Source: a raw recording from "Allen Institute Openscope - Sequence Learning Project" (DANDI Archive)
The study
Head-fixed mice on a running wheel passively watch three 2 s greyscale natural movie clips (A, B, C) while two-photon microscopy images four visual cortical areas at two depths each. Random-order sessions come before and after training sessions that repeat A-B-C; the study asks whether cortical neurons come to predict a learned sequence, and whether several areas share this.

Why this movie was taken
It is one excerpt of many, not chosen for its content, from a training session (repeats 55-65 of 500, 5 min in; two earlier training sessions on record). Awake male mouse 690567, 145 days, Cux2-CreERT2;Camk2a-tTA;Ai93: GCaMP6f in upper-layer excitatory neurons, brighter when a cell fires. Single plane, posteromedial visual cortex (PM), 275 µm deep. Left: fluorescence, fixed contrast. Right: dF/F against each pixel's median in this clip, 0% black to +52% white, so steady brightness is not shown; speckle is noise. 142 frames, about 0.42 s apart, each averaging 4 raw frames, so fast events are blurred; 1.2 µm per pixel; motion-corrected by the authors. Onsets every 6 s: A from -1.2 s, B from 0.8 s, C from 2.8 s, with no gaps. Running was recorded at about 9-27 s (3 s means up to 13 cm/s, highest at 18-24 s), otherwise near zero.

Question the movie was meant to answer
Which cells, if any, change in brightness, when, and is there any consistent relation to clip, sequence position or running?

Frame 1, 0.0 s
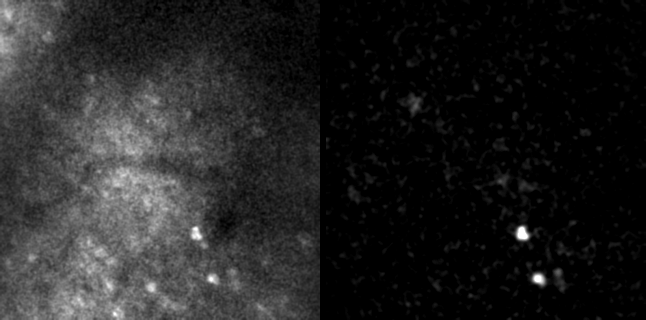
Upper-layer excitatory neurons of PM, a higher visual area, are being watched while an awake mouse sees a familiar A-B-C series of movies. At 275 µm the plane probably lies in deep layer 2/3 or near layer 4, where such cells combine input from V1, other cortical areas and thalamus. When one spikes, calcium enters through voltage-gated channels and binds GCaMP6f, which brightens within tens to hundreds of milliseconds and fades over several hundred milliseconds or more as calcium is cleared. In other work, upper-layer firing is sparse and shaped by both image content and locomotion. This excerpt asks whether any cell here follows a clip, its place in the sequence, or running.

Right now the mouse is still and clip A has been on for 1.2 s. Two neighbouring neurons are strongly active, with compact soma-sized signals far above their own medians, while nearly all the remaining tissue stays near baseline. A weaker patch beside the lower cell may be a third neuron or its processes. The diffuse glow is mostly neuropil, and the dark bands crossing it are probably blood vessels or their shadows. Both cells were already bright when the excerpt opened, so one frame cannot tie them to clip A.

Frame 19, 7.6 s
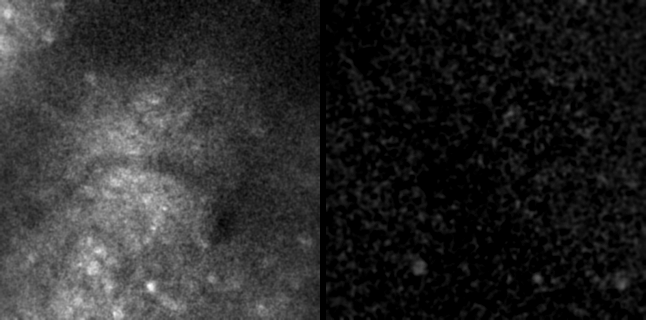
One neuron fires again around clip A, before the mouse runs, so locomotion is an unlikely driver. The lower of the two cells seen at the start fell near baseline through B and most of C, brightened in the 4.6 s sample, stayed near the display ceiling from 5.0 to 6.3 s, and had almost faded by 7.6 s. The weak patch beside it resolves into two neighbouring neurons: one peaks at 4.6 s, at the end of C, the other at 5.9-6.3 s, late in A.

The partner cell above faded into B, with a brief second rise at 2.1 s, and stays quiet in this A, so reliability differs between cells. Other cells fire elsewhere in the cycle: one across the A-to-B change (0.4-1.3 s), one at the ceiling 1.4 s into C and gone within a second, and one nearer the top that peaks 0.7 s into A.

Each sample averages about 0.4 s, so the 4.6 s one may include A's onset at 4.8 s. A fast visual response, late-C drive or anticipation all remain possible, and two passes of A cannot separate image content from sequence position.

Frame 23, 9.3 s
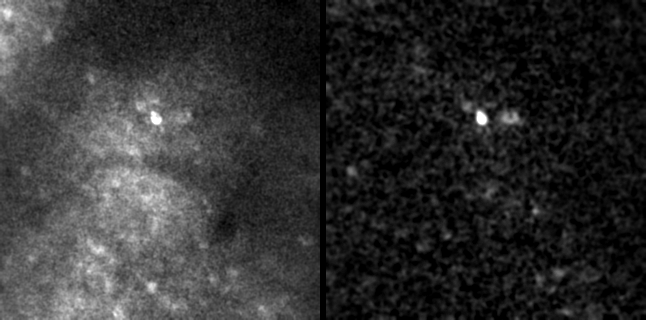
Late in B, a different small group of PM neurons becomes active, and the group changes again as C begins, as expected if sparse activity follows the changing image. One cell below the arched dark band, only faint at 7.6 s, is strongly active at 8.0 and 8.4 s and nearly gone by C onset. Another cell near the same edge of the field stays bright through 8.8 s, while one just inside the arch brightens briefly around 8.4 s. Brief spike bursts followed by calcium clearance would explain these short signals.

By 9.3 s, 0.5 s into C, a neuron beyond the band has gone from baseline to intense activity within about 0.4 s. The broader patch beside it, probably another cell or its processes, had been active since late B, so C did not start it.

Running begins at about the same time as C, so a visual response cannot yet be separated from locomotion or arousal. The next C passes, still during running, can test repeatability but not remove that confound.

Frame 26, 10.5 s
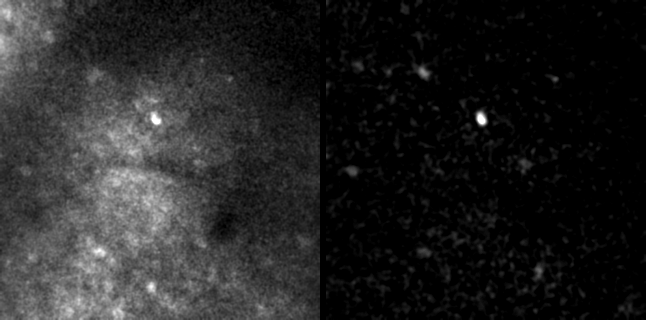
One PM neuron keeps firing through most of clip C, while others around it take brief turns. The intense cell stays at the display ceiling from 0.5 to 1.7 s into C, with only its footprint shrinking at the end. GCaMP6f should fade noticeably within about a second of a single burst, so repeated spiking is likely, though clipping hides its exact course. The patch beside it fades steadily, supporting a separate source.

A neuron nearer the top of the field switches on by 9.7 s and persists, weakening. Cells at the end of the dark band, inside the arch and farther out peak around 10.1 s and weaken or vanish by 10.5 s. These staggered times argue against one shared running signal driving them all, and fit responses to successive images.

The diffuse glow falls from 9.7 to 10.5 s, mostly by an equal amount over bright and dark parts of the field. That pattern fits stray light from the stimulus screen, which changes with the clip; in a random-order session of this mouse it also rises and falls with C. The dimming therefore says little about neuropil activity or blood volume.

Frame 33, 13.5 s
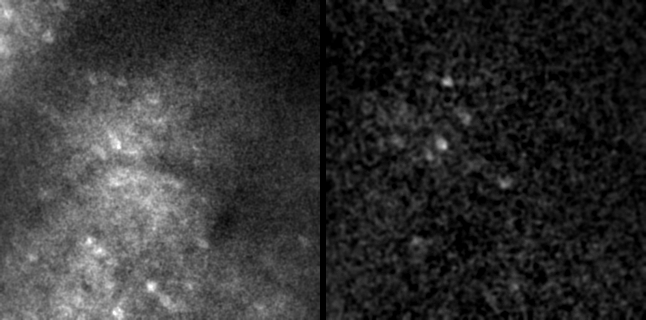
The neuron that dominated clip C stops firing as C ends, then fires again about 1 s into clip A, so it is not exclusive to C. Its signal shrinks at 10.9 s and is almost gone by 11.4 s, as expected from calcium clearance once spiking stops. By 11.8 s it is bright again, alongside an intensely active neighbour and several weaker cells, including a scattered group below the dark vessel-like band; the neuron active in both earlier A passes is among these, only weakly. A cell nearer the top of the field, just beside the one active in C, takes over at 12.2 s and is still bright at 12.6 s, when most others have faded. Running continues throughout, so it alone cannot set these on-off times; image content or sequence position remain possible.

PM is nearly quiet at 13.0 s, just after B onset. At 13.5 s several cells show modest signals while a diffuse rise covers bright and dark tissue alike. Stray light from B's images on the screen probably explains most of that rise, which also follows B in a random-order session of this mouse. The tissue's fine structure does not change, so axial movement is not needed. The two clearest cells, above the band, may be firing in B, but this is one pass.

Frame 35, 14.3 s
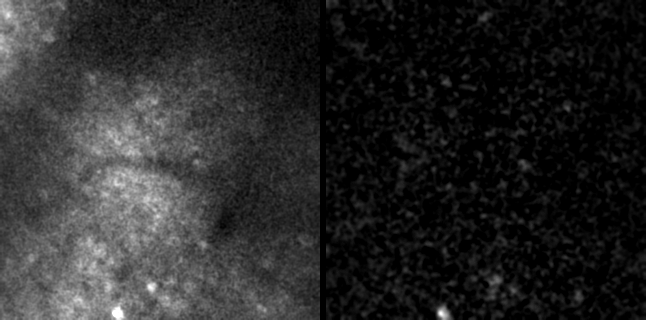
PM activity narrows to one strongly firing neuron in the second half of B, while the group seen at 13.5 s falls silent. That neuron, at the lower edge of the field, is near its own median at 13.5 s, intensely active by 13.9 s (1.1 s into B) and still strong at 14.3 s. It brightens while its companions fade, so a shared rise in arousal cannot explain it; repeated spiking probably does. It was silent in the previous B, when other cells near this edge fired, the nearest about 60 µm away, so this is not a repeat of that late-B response.

The other cells fade unevenly. The uppermost holds through 13.9 s, while the one above the dark band is already weaker, and both are near baseline by 14.3 s, a pace that calcium clearance fits. The diffuse glow falls mostly by an equal amount in bright and dark tissue, as light from the screen would, and the fine structure stays the same, so no shift of the imaging plane is needed.

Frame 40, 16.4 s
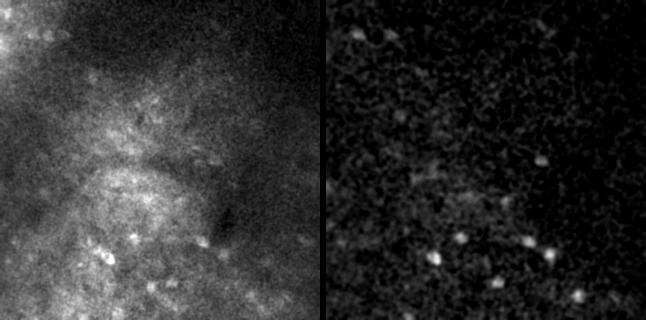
PM hands activity from late B into C through overlapping groups of neurons. The lower-edge neuron fades as its spiking stops. In the 14.7 s sample, around C onset, four others are active. Two are quiet by 15.1 s, while a cell low in the field and one past the end of the dark band persist, then reach a peak 0.8-1.2 s into C. They probably spike again under C's images. Because each sample averages about 0.4 s, their start could be late drive from B, anticipation or a fast response to C. The cell past the band was also weakly active from the start of the first C, before the mouse ran, so running is not its only driver.

Their courses differ: the low cell weakens from 16.0 s, the other by 16.4 s, while a third joins farther up and a lower-edge cell reaches the display ceiling at 16.0 s. At 16.4 s, late in C, at least four neurons below the band and a pair near the top are active together. The neuropil under the arch brightens beyond what the screen's stray light adds, so common visual or running-related drive is plausible.

No cell here repeats the previous C's near-continuous firing to about 1.7 s at full strength.

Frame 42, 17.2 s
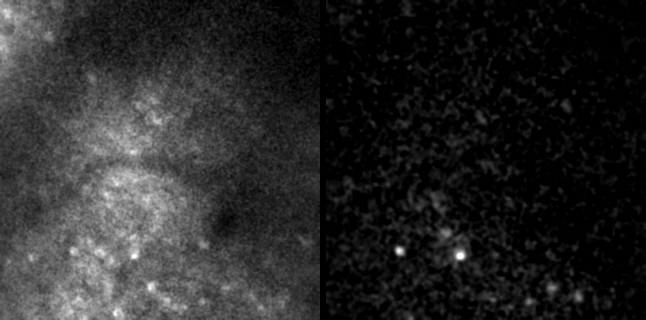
PM turns over its active group again as C gives way to A. The neurons that lit up together late in C do not share one decay. Most are already fading at 16.8 s, as A begins, but one low in the field and another beyond the dark band hold most of their brightness, probably through further spiking. By 17.2 s, 0.4 s into A, both are near baseline, and two different sites below the arch have become intensely active, one near the display ceiling.

A fast response to A's first images could explain these, as could a running-related burst. The tissue between the cells keeps the same fine structure across the change, so the turnover probably reflects which neurons spike, not a shift in imaging depth. The low cell's drop within about 0.4 s is fast but within what GCaMP6f clearance allows after a modest burst. Neither new site is the A-active neuron seen before running, which stays near baseline here. A therefore recruits different cells on different passes, and A selectivity remains unproven.

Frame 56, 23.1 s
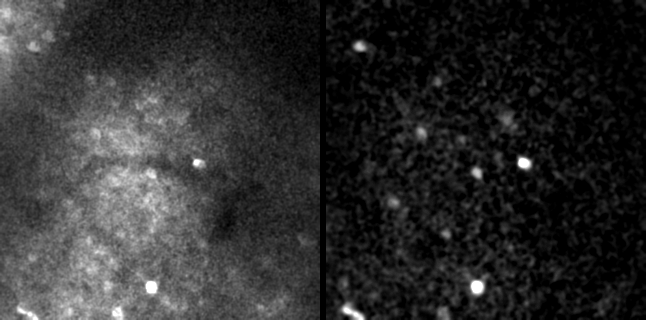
PM thins to a few active cells through B, although the mouse is now in its fastest running period, so running alone does not keep the population firing. Of the two sites active early in A, both are off by 18.1 s; a cell between them reaches the display ceiling at 17.7 s and falls. Another, low in the field, is intense from 18.1 to 18.9 s and fades slowly through B. The strong late-B firing at the lower edge does not repeat.

C recruits neurons in turn. One is bright 0.2 s into C and nearly gone by 22.3 s. At 21.5 s a low neuron saturates, and for that sample its arbor lights up: thin branching processes spread from the soma, one reaching over 100 µm toward the dark band. They are near baseline by 21.9 s while the soma stays saturated. Spikes propagating back into dendrites would explain this, though synaptic input could add to it.

By 23.1 s, 0.3 s into A, this cell and the band-end cell remain saturated, so continued spiking is likely, while a third below the band has faded. The band-end cell is the one active late in the first running C; the second pass used a neighbour. A lower-edge cell, bright since 22.7 s, gains an elongated strand at 23.1 s, probably a dendrite or adjoining cell.

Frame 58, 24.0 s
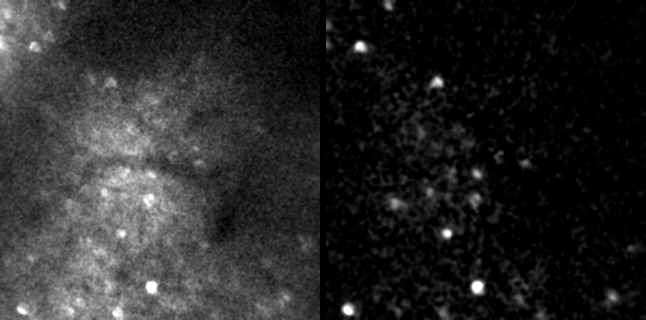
PM adds a burst of new neurons about 0.8 s into A while several cells keep firing from C. The low cell stays at the display ceiling from 23.1 to 24.0 s, and a lower-edge cell and one in the upper corner also stay strong, probably from repeated spiking. The band-end cell weakens at 23.6 s and is nearly at baseline by 24.0 s, as expected from calcium clearance. At 23.6 s two cells below the band, weaker just before, become saturated; the upper then fades, while the lower remains bright. A broader soma beside the lower one also peaks at 23.6 s.

A's images could drive this burst, and the pass at 11.8 s also had scattered activity below the band, but both occurred during running. The tissue glows more at 23.1-23.6 s than the screen's stray light can explain, so the neuropil is probably recruited too. Fine structure departs slightly at 23.6 s and recovers by 24.0 s, so a small depth change cannot be excluded, but many cells are active then, and persistent cells stay in place. The strand beside the lower-edge soma fades while the soma itself stays bright.

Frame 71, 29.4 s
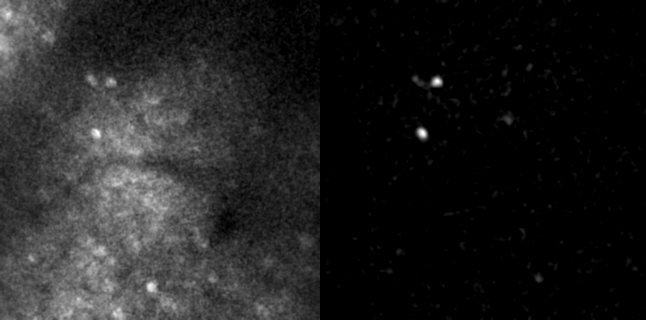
PM quiets through B, then keeps recruiting brief, sparse groups in C and A after running stops at about 27 s, so locomotion is not required. The low cell fades over about 2 s from B onset, slower than a single burst should clear, so tapering spiking probably contributes. B opens with several cells still bright: one at the top edge, one in the upper corner and a brief strong response at the dark band 0.4 s in. The top-edge cell lasts into C.

In C, a neuron well below the band is at the display ceiling 0.5-1.0 s after onset and gone by 1.8 s, suggesting one brief burst. Two adjacent top cells then hand over: one is active from 0.5 s into C, both are weak late in C, and its partner peaks 0.2 s into A. That partner was also active 1.2 s into the previous A. Image or sequence tuning is plausible, though the late-C start complicates a purely A-driven account.

The neuron active in the first A passes returns, moderate at 28.6 s and strong at 29.0 s, the same timing around A onset as at 4.6-5.0 s and again with the mouse still. A cell above the band is intense by 29.4 s.

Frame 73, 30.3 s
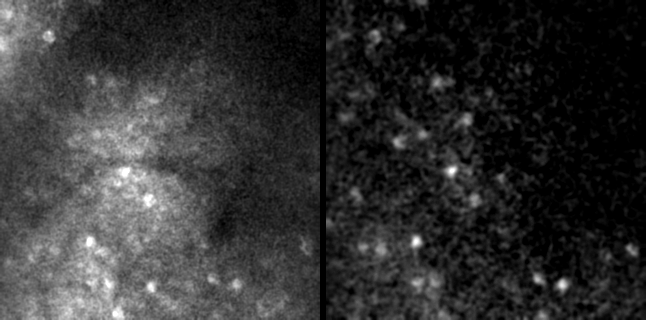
PM shifts from a few active neurons to a broad, near-simultaneous recruitment late in clip A, with the mouse no longer running, so locomotion is not needed for this kind of group event. At 1.1 s into A the top cell is already fading as calcium clears, while the neuron above the dark band stays bright, then drops by 1.5 s. Low in the field, the neuron active in the first A passes fires again at 29.9 s and weakens as its neighbour strengthens to 30.3 s. The same neighbour lit at the same 1.1-1.5 s into A before the run, so this pair repeats at one clip time.

By 30.3 s, at least twenty sites brighten together, strongest in one cell just under the band and another farther below, and the surrounding tissue rises by about 7% while the dark parts of the field do not, so the rise is not stray light from the screen. Neuropil as well as somata is probably recruited. Shared visual input or a brief arousal change could do this. Fine structure stays normal, which makes a depth shift unlikely. Scattered activity below the band also occurred during A at 11.8 and 23.6 s, but with different timing.

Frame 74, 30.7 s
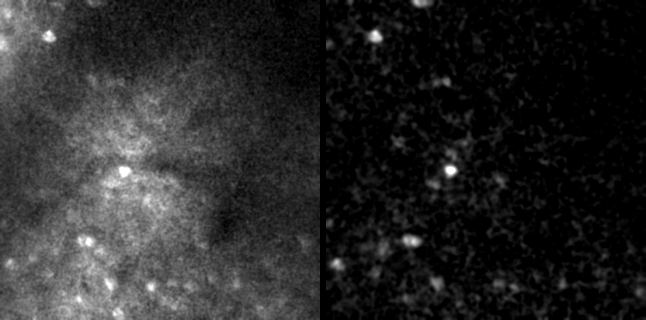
PM's broad late-A recruitment ends within about 0.4 s, leaving a few strongly active neurons as A gives way to B. The cell just under the dark band climbs to the display ceiling while most of its companions fall, so it is probably still spiking rather than following a shared tissue-wide change. A cell near the top and one at the top edge, both weaker at 30.3 s, also strengthen.

The A-active neuron low in the field drops close to baseline and its neighbour falls by more than half, as do several cells scattered around the band. GCaMP6f can clear a small transient this fast, so brief, weak firing explains most of them. The neuropil falls at the same moment, by more than half, as expected if its axons and dendrites shared the brief event. The compact lower soma gains a second lobe, probably an adjoining neuron switching on, since the first stays bright in place. Fine structure is normal at both moments, so imaging depth probably did not shape the event.

The timing, 1.9 s into A, makes late-A drive likelier than a B response, although a sample averaging about 0.4 s may include the first images of B.

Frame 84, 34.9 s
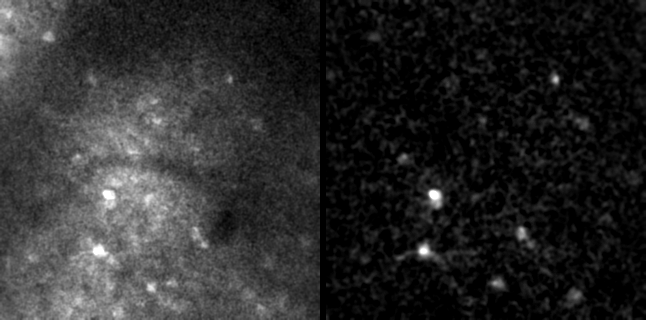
PM falls nearly silent 0.8 s into B, then builds a sparse sequence into C with the mouse stationary, so running is not needed for either pattern. The late-A companions are mostly off by 31.6 s, and a cell near the edge that opens B is fading. A low neuron, moderate at 32.0 s, is at the display ceiling by 32.4 s, 0.4 s before C, so C's images cannot have started it. It stays strong until 33.7 s, then fades as calcium clears. A weaker neuron past the band's end joins at C onset. These are the same two neurons that overlapped from B into C during running at 14.7-16.4 s, so the pairing repeats in both states. The second was also active in the first C.

Below the dark band, another neuron is bright 0.9 s into C and still saturated at 34.9 s, probably from repeated spiking. The cell that fired at this phase of the previous C was a different one, about 70 µm away.

A new soma is intense at 34.9 s, only 0.1 s into A, so late-C drive, anticipation or a very fast A response are possible. Thin processes flank it, probably in-plane dendrites carrying spike-evoked calcium.

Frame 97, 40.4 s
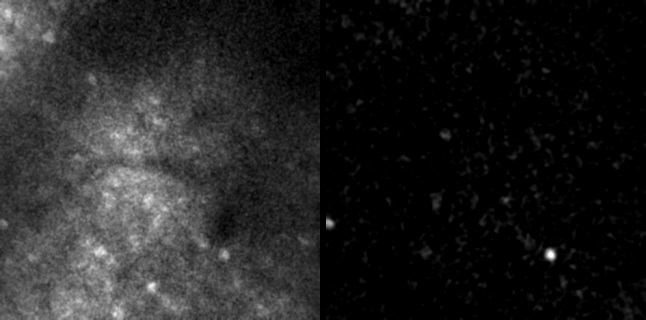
PM recruits a strong group during A that carries into B, then thins in C, all with the mouse nearly still. The soma seen at A onset drops within 0.4 s, then returns to the display ceiling from 1.0 s into A and stays bright into B, so it spikes in at least two episodes. Its flanking processes brighten and fade with it, supporting in-plane dendrites. By 1.0 s into A, cells at the near end of the arch, low in the field, near the top and at the lower edge are also intense. The arch-end and lower-edge cells hold; the others fade, so one shared rise cannot explain them all.

This is the busiest B so far: a top cell, one beyond the band and the neighbour of the A-active neuron all fire in it, so that neighbour is not exclusive to A. Late in B, the low soma's site becomes double as an adjoining cell joins.

The under-band neuron that saturated from the previous C into A fires again with an adjacent cell from late B to 0.7 s into C, alongside a cell inside the arch, and all have faded by 1.6 s. By then the neuron past the band's end, active in three earlier Cs, is bright.

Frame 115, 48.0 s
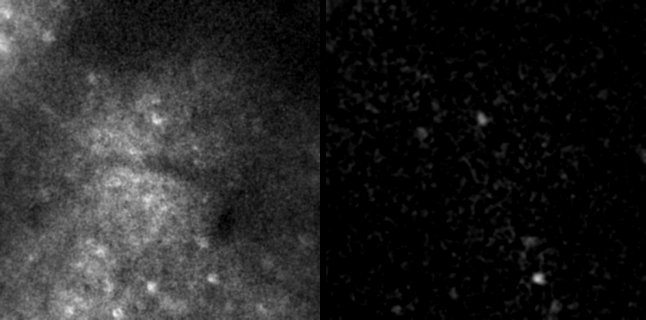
PM's neurons fire more sparsely here, even during A, although the mouse stays still and the same clips continue. The cell past the band's end, intense late in C, is at baseline 0.9 s into A. A neuron above the band is then at the display ceiling. It is the cell that was intense 0.6 s into A at 29.4 s, so it repeats in A, though it fired little in the pass between. A neuron inside the arch saturates at 42.1 s, 1.3 s into A, having also fired around the preceding C onset, and is gone by B. The cell above the band is weak by then and stays faintly raised late in B, longer than one burst should last, so occasional further spikes are likely.

B is again nearly empty. In C, the cell nearer the top that dominated C at 9.3-10.5 s is weakly active at 0.6 s, stronger at 1.9 s, and visible again 1.2 s into A, so it does not respect the clip boundary.

In this latest A the lead neuron, low in the field, is the one active in the first A passes and at 29.0-29.9 s. It favours A but skips several passes. Arousal or adaptation could set which passes recruit it.

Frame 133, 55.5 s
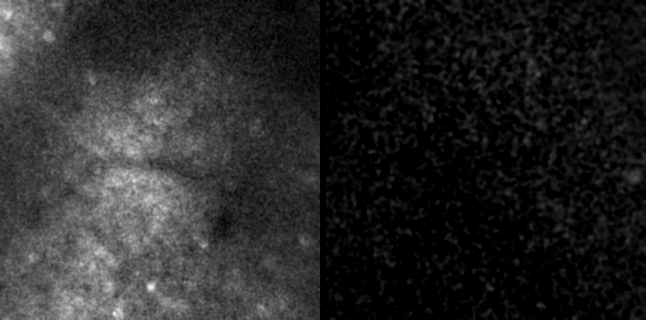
PM stays at its sparsest here while the mouse sits still. Usually no more than one to three neurons fire clearly in any sample, even though all three clips keep playing. The A-preferring neuron low in the field is near baseline 0.4 s into B. An isolated neuron far beyond the band, faintly active at B onset, is then at the display ceiling, and 0.8 s into B a second one, also seen late in C at 16.4 s, saturates as the first fades. Both then fade, as short bursts and calcium clearance predict. B can therefore recruit strong early responses, though carry-over from late A is possible.

Late in B, the band-end cell and its neighbour are moderately active. In C, the neuron that dominated C at 9.3-10.5 s fires at 51.3 s, and a separate cell at 52.2 s, each for about one sample. The under-band neuron, bright in two earlier Cs, is silent, which further weakens reliable C tuning.

A cell near the top fires 1.5 s into A and is gone by 0.7 s into B. It is the neuron that was intense 1.4 s into A at 12.2 s during running, a repeat at the same clip time after several silent passes.

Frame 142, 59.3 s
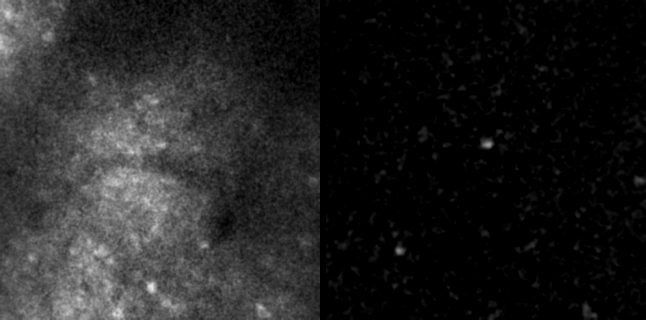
PM stays sparse to the end of the excerpt, with single neurons firing briefly around the clip changes while the mouse sits still. Late B is almost silent. The arch-end cell that was intense in A at 35.8 s brightens in the 56.8 s sample, at C onset, and fades within about 0.4 s. The sample averages about 0.4 s, so late-B drive, anticipation or a fast response to C all fit. At 1.3 s into C no neuron is clearly active, so the under-band neuron misses another C.

An upper cell, faint at 57.2 s, is bright 0.1 s into A and gone by 0.5 s, when a cell just above the dark band and another low in the field have replaced it. The low one also lit 0.2-0.4 s into A at 17.2, 29.0 and 41.2 s, so it is a weak, unreliable repeat at A onset.

Across the excerpt, A recruits more neurons than B in most passes, and a few cells return at the same clip time, but none does so every time. Running is not required, though firing stayed high for about 15 s after it stopped and then became much sparser.

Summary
Upper-layer excitatory PM neurons combine input from V1, other cortical areas and thalamus. Spikes admit calcium, which brightens GCaMP6f until the calcium is cleared. Here a small, changing minority of neurons fires at any moment: two neighbours at 0.0 s, largely different cells at the same phase of A at 24.0 s, and two weaker ones at 59.3 s. Many signals last under a second, fitting brief bursts. Others stay saturated longer, probably through repeated spiking: one during C at 9.3-10.5 s, another from C into A at 21.5-24.4 s.

Activity turns over within clips and across their boundaries. Some 2 sites per sample are active before the run, about 6 during it (9-27 s), 5 to 6 until about 42 s, then fewer than one. A broad group brightens at 30.3 s. The diffuse glow also rises and falls with each clip, but mostly by the same amount over dark and bright tissue, as stray light from the stimulus screen would. Fine structure gives little sign of axial brain movement.

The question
Partly answered. Many neurons change, and a few recur at the same point in the cycle, though none on every pass. One fires in A at 0.0, 5.0-6.7, 29.0-29.9 and 48.0 s, with and just after a rise at the end of C, but is silent in several As. Its neighbour follows it late in A twice, then fires in B. One cell past the band fires in four Cs (2.9, 15.6, 32.8 and 40.4 s). With well over a hundred sites watched, chance cannot be excluded for any single cell. As a population, however, patterns at the same point of the cycle resemble each other across passes more than phase-shuffled ones do, so there is a weak relation to the sequence. A recruits more neurons than B in 7 of 10 passes. In V1, movie responses are similarly brief and well timed but variable in strength [PMC8397750], and single spikes are often missed in this mouse line [PMC8060029].

Running is not required: cells fired strongly at 0.0 and 34.9 s without it. Activity was higher during the run and for about 15 s after it, so slowly changing arousal is plausible, but one run cannot show this; other work finds net activity in PM often falls with running speed [PMC8967903]. Because order is fixed, image content and sequence position cannot be separated.

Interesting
1. Some neurons start before or around a clip change and fire across it. The same pair did so from B into C during running (14.7-16.4 s) and at rest (32.0-34.1 s); one member clearly began before C in the second. This could be anticipation, late drive from the previous clip or persistent activity. I am confident of the repeat, not its cause. Random-order sessions and omitted clips, with the same cells tracked, would test it.

2. At least twenty sites and the surrounding tissue brighten together at 30.3 s, after running stopped, and most fall within 0.4 s. Dark parts of the field and the fine structure do not change, so stray light and depth shift are unlikely. Shared visual drive or brief arousal could explain it; pupil recordings and more passes would separate them.

3. A low neuron's branching arbor, over 100 µm long, lights for one sample at 21.5 s as its soma saturates, and processes beside another soma brighten and fade with it at 34.9-37.0 s. These are probably dendrites carrying calcium from back-propagating spikes, with local synaptic events as an alternative. Their soma-linked timing makes me moderately confident of the first. Fast soma-dendrite imaging with sparse labelling could show whether dendritic signals ever occur alone.

